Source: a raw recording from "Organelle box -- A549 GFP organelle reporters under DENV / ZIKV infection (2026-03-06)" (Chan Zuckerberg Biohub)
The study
Live A549 human lung adenocarcinoma cells, each well carrying one of six GFP-tagged organelle markers, were imaged in 3D every 6 hours on a spinning-disk confocal. The conditions were Dengue virus, Zika virus and two uninfected replicate wells, so that organelles and cell state could be compared with and without infection.

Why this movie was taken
It is one uninfected control field (well B5) for the ATP1B3 marker, which was filmed in 18 uninfected, 9 Dengue and 9 Zika fields. No virus was added to this well. Left panel: GFP-tagged ATP1B3, a plasma membrane marker, as a maximum projection that may not span the whole cell depth, shown with gamma 0.7; the brightest parts can saturate. Right panel: label-free phase of the same field, one plane, reconstructed from brightfield. Scale 0.353 µm per pixel. There are only 4 frames, at 0, 6, 12 and 18 h after the first frame, so cells can move, divide or detach unseen between them. Bleaching, drift and focus are not corrected. Nobody chose the field for an event.

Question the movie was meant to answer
In uninfected cells, do the ATP1B3 signal, cell shape, number and arrangement change over 18 h, and if so how, as a baseline for the infected wells?

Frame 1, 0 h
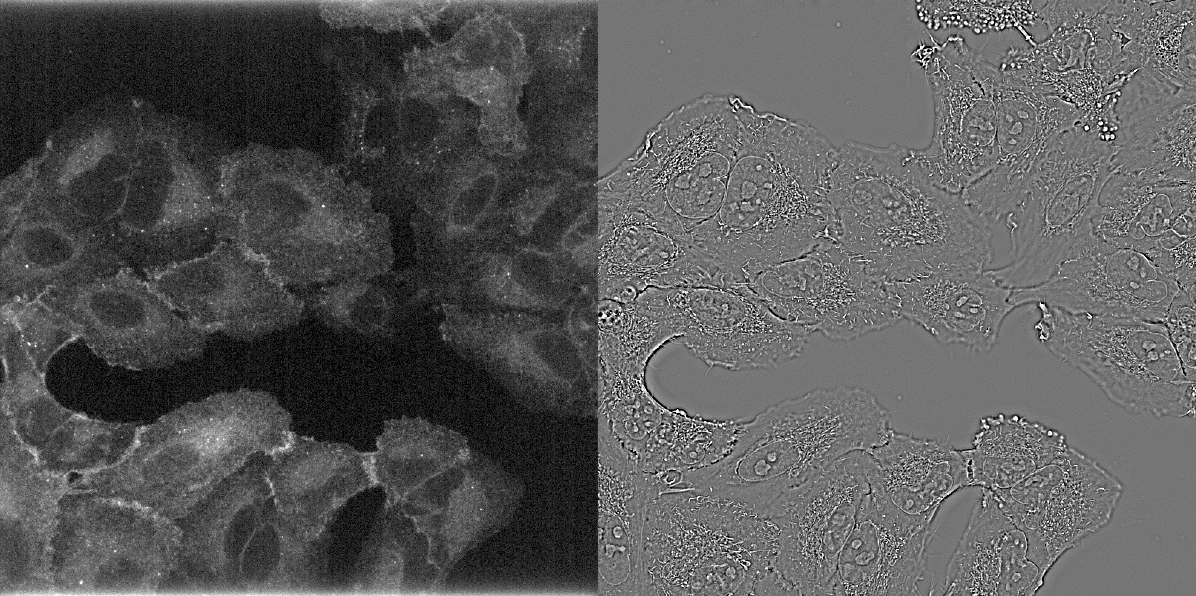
These A549 lung epithelial cells carry a GFP tag on ATP1B3, the β3 subunit of the Na⁺/K⁺-ATPase. From other work, β subunits fold with the catalytic α subunit in the ER and escort it through the Golgi to the plasma membrane. There the pump exports three Na⁺ for two K⁺ per ATP, sustaining ion gradients, membrane potential and cell volume. This virus-free well asks how pump distribution, cell shape and number drift over 18 h by themselves, so infection effects can be judged against them.

The cells form a sub-confluent, well-spread epithelial sheet, joined in islands around open substrate. ATP1B3 is strongest along many cell–cell borders, where two membranes meet and stand nearly upright, and fainter over the flat cell surfaces. Nuclei exclude it; the haze beside them and scattered puncta are probably secretory and endosomal pools, though surface membrane projects into the same image. Signal varies between neighbours, reflecting expression, thickness or the depth captured.

Phase shows intact nuclei with prominent nucleoli, granular cytoplasm and thin lamellae at free edges, so most cells look like healthy interphase cells. A smooth concave margin at one gap suggests contractile tension. A few knobbly, beaded edges could be blebs or retracting membrane.

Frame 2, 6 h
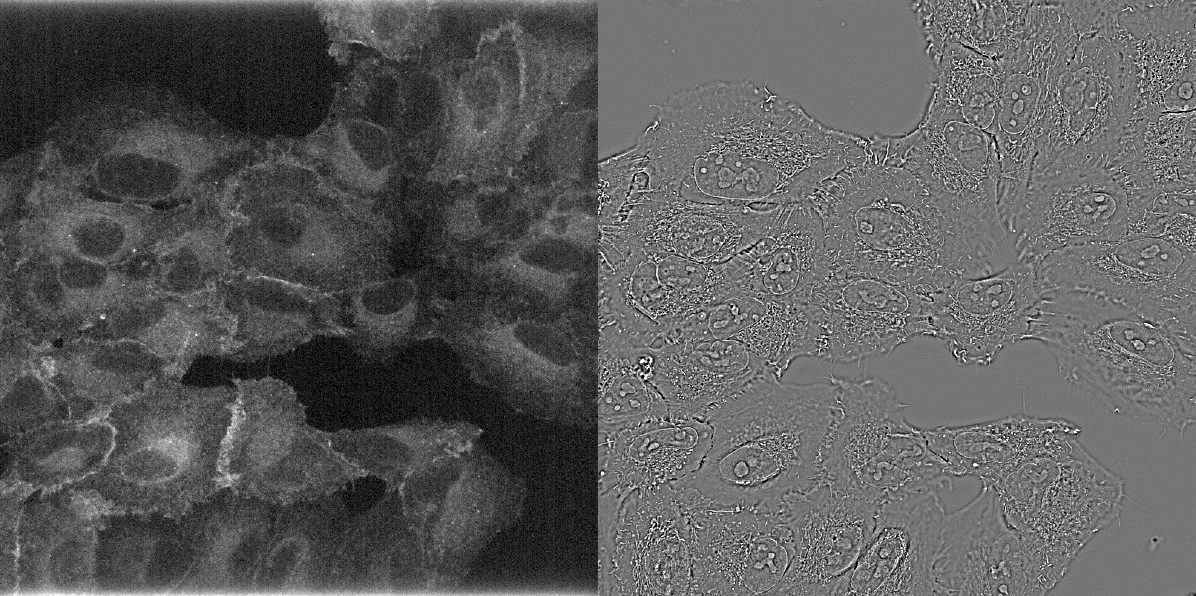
The islands are closing the space between them, so an uninfected sheet rearranges substantially within 6 h: cells cover about 82% of the field, from 75%. Cells have advanced from both sides into the cleft's inner end, moving its blind tip almost 50 µm and replacing the smooth concave margin with new ATP1B3-lined contacts. The upper island and the group beside it already touched through thin lamellae at 0 h, and have now nearly closed the slit left between them. Probably Rac/Arp2/3-driven lamellae extend first, then cadherin contacts form and actomyosin tightens the margins; the smoother arc of free edge where the islands meet fits such tension.

Beside the cell with bright perinuclear ATP1B3, a short contact has apparently lengthened from about 13 to 36 µm, as a ragged band about 3 µm wide. Overlapping or folded membranes would add signal there without new pump synthesis; local enrichment is the alternative.

Several small nuclei now lie close together in the upper island, two of them abutting. They could be daughters, a binucleate cell or incoming cells, since no mitosis was caught. The knobbly edges have largely gone, favouring transient blebbing or retraction over progressive death, though those cells cannot be tracked with certainty. One small granular, ATP1B3-bright body now sits where the cleft's inner end was, probably debris.

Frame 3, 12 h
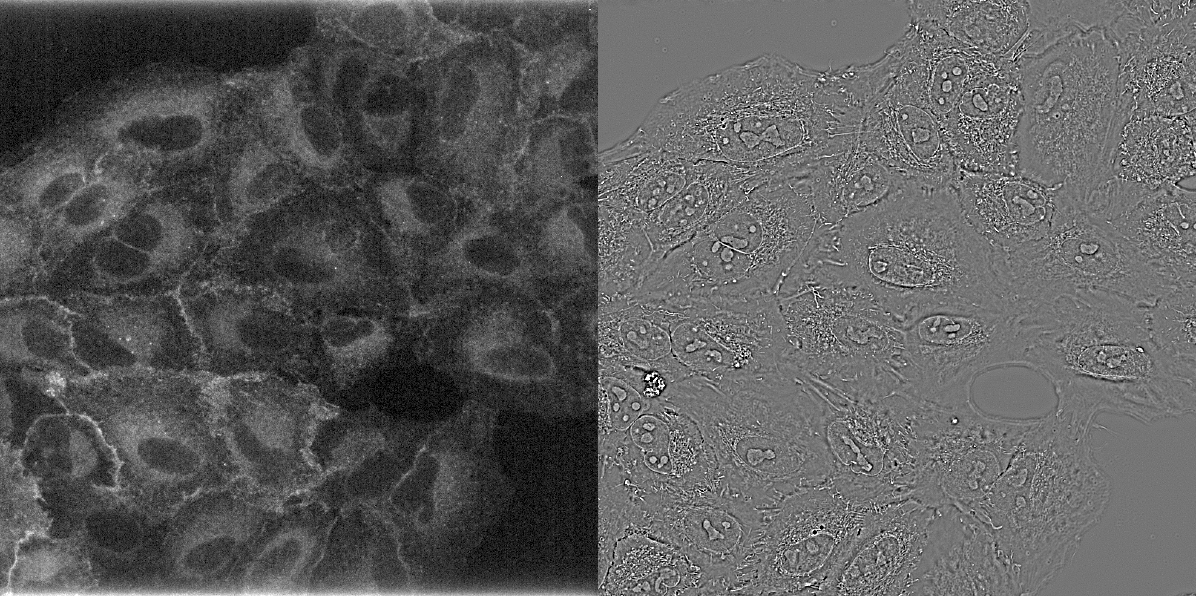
The uninfected sheet is closing its remaining cleft, and cells now cover about 87% of the field. Cells on both sides have met along ATP1B3-lined borders, and thin lamellae now bridge the cleft's mouth, leaving one smooth oval hole of about 340 µm² in phase. Probably lamellae crawl in first while an actomyosin cable tightens the rim; in other epithelia crawling dominates at convex edges and cable contraction at concave ones (PMC12527913). ATP1B3 shows a dark area about twice the phase hole, so these lamellae are either too thin to give much signal or outside the projection. The upper notch has also become shallower, and the small gap in the lower island has filled.

The wide ATP1B3 band still follows the contact between the same two cells, as far as their nuclei can be matched. It is about as long and wide, but patchier, standing out 1.7-fold over the nearby surface instead of 2.2-fold. The contact therefore loosened its enrichment without losing it, which does not separate membrane overlap or ruffling from a pump-rich domain. Other contacts have sharpened.

Two pairs of nuclei abut across fine ATP1B3 lines. The lower pair is probably the one already abutting at 6 h: a binucleate cell with ER squeezed between its nuclei, or daughters with a young border. In the upper pair the line runs on into a cell contact, favouring two cells. The granular, refractile body has persisted and looks larger, and is probably dying-cell debris, but its neighbours remain flat and intact.

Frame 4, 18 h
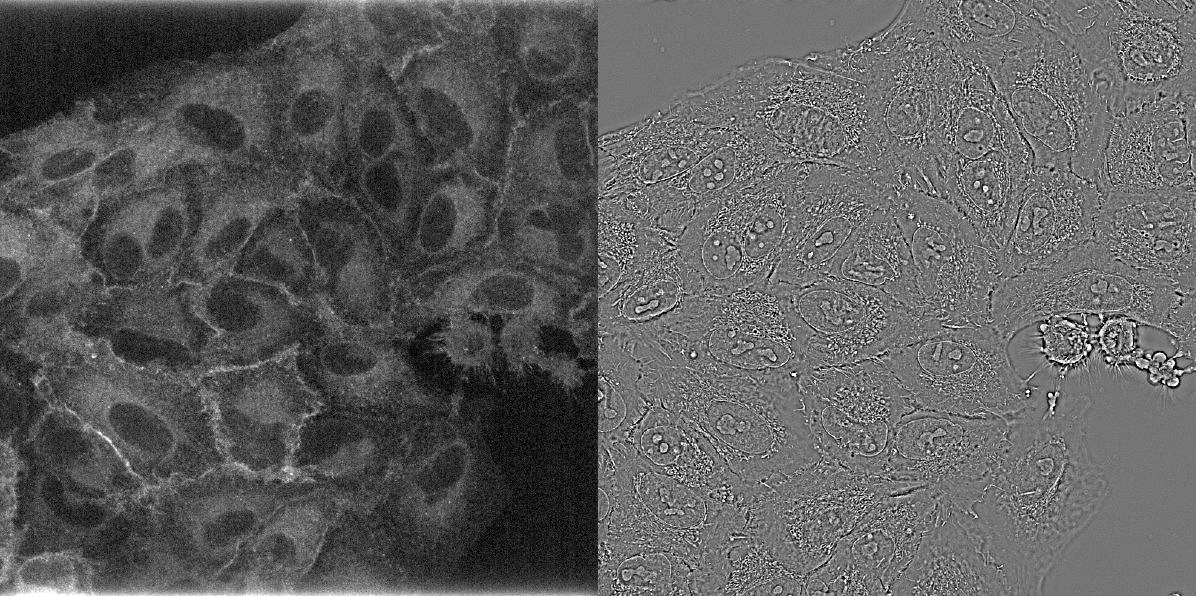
The sheet reopens beside the place where it is closing. Cells have crawled over about three quarters of the 12 h oval hole, led by an ATP1B3-bearing lamella from the cell next to it. But the spread cell that formed the far side of the hole and held the bridge is no longer recognisable. Two rounded cells, with centres about 19 µm apart, now sit within some 10 µm of its former nucleus, with bare pockets around them and ATP1B3-positive spikes that look like retraction fibres. A division is the likeliest reading: in other epithelial cells mitotic rounding leaves such fibres, along which daughters respread into the mother's footprint (PMC7614879). The mitosis itself fell between frames, and detachment or apoptosis remains possible; the beaded vesicle cluster beside the pair shows blebbing, or a dying fragment. Part of the thin lamella from the opposite bank survives, so rounding probably withdrew one side of the bridge.

Elsewhere the sheet has packed more tightly, although cover hardly rises (87 to 88%). Smaller cells occupy the former large, spread cell's place; two nuclei flank its old nuclear position across a straight ATP1B3 border, so it too may have divided. Borders are straighter and sharper, probably as contacts mature. The wide ATP1B3 band again stands out, as one thick scalloped side of a polygonal cell, so this contact has stayed enriched since 6 h. The lower pair of nuclei now shows no distinct line between them, favouring a binucleate cell over new daughters, if they are the same pair.

Most cells keep intact nuclei and spread shapes, so this baseline already includes local rounding and contact turnover without virus.

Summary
Uninfected A549 cells form a motile epithelial sheet. From other work, ATP1B3 partners the Na⁺/K⁺-ATPase α subunit, whose pumping maintains ion gradients and cell volume; β subunits also chaperone α and its delivery to the surface (PMC8192048). At 0 h, islands that touch through thin lamellae surround a wide cleft, with ATP1B3 concentrated at many cell–cell borders and fainter over flat surfaces. By 6 h, cells have moved into the cleft's inner end, and one contact carries a broad ATP1B3 band. At 12 h, thin lamellae bridge the cleft's mouth around one oval hole, and that band is patchier. By 18 h, cells cover most of that hole and the interior is more tightly packed. But the spread cell on the hole's far side has been replaced by two rounded cells with spiky ATP1B3-positive edges, beside a bleb-like cluster, and bare substrate has opened around them. Probably protrusion, adhesion and actomyosin tension drive closure, while rounding for division reopened it locally; death is the alternative. None of these causes was imaged directly. Most cells remain spread, with intact nuclei.

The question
Yes: shape, number and arrangement change without virus, but the movie answers only partly. Cells cover about 75, 82, 87 and 88% of the field at 0, 6, 12 and 18 h, so most closure falls in the first 12 h; the upper free margin still advances and smooths through 18 h. Visible nuclei number roughly 28, 32, 33 and 37 by eye. Nuclei therefore keep pace with the covered area, so spreading alone does not explain closure; division or migration into view must contribute, and no mitosis was caught. ATP1B3 stays at borders, over cell surfaces and in perinuclear haze, while individual contacts sharpen, broaden or fade. Mean ATP1B3 signal over the cells, less background, shows no decline: it ends about 11% higher here, and about 9% and 26% higher in two other uninfected fields. Bleaching, focus and projection depth are uncontrolled, so a change in pump amount cannot be inferred. One field cannot set the baseline's frequency or variability.

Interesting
1. One contact broadens by 6 h, standing out 2.2-fold over the nearby surface; it falls to 1.7-fold at 12 h and is back at 2.0-fold at 18 h, as one scalloped side of a polygonal cell, apparently the same partner. It stays about 3 µm wide. Folded or overlapping membranes could explain this without new pump synthesis, but a lasting pump-rich contact is not excluded. Confidence is moderate for persistence, low for cause. Image a general membrane dye with ATP1B3 in full-depth stacks every few minutes; a constant ratio would favour folding.

2. The ATP1B3-dark area at 12 h is about twice the phase hole. Its lamellae may be too thin, pump-poor or outside the projection. The mismatch is clear; its cause is uncertain. Compare a membrane dye and ATP1B3 at the basal plane.

3. A spread cell beside the closing hole at 12 h gives way to two rounded, spiky cells by 18 h, and substrate reopens around them. In another field of the same well, a spread cell at a gap edge is likewise replaced by two rounded, spiky cells between 12 and 18 h. Division may thus withdraw lamellae and reopen gaps in a healthy sheet. The replacement is clear; division has moderate confidence, since death is not excluded. Film every 5–10 min with histone and caspase-3/7 reporters, and test whether reopening follows mitotic rounding or caspase activation.

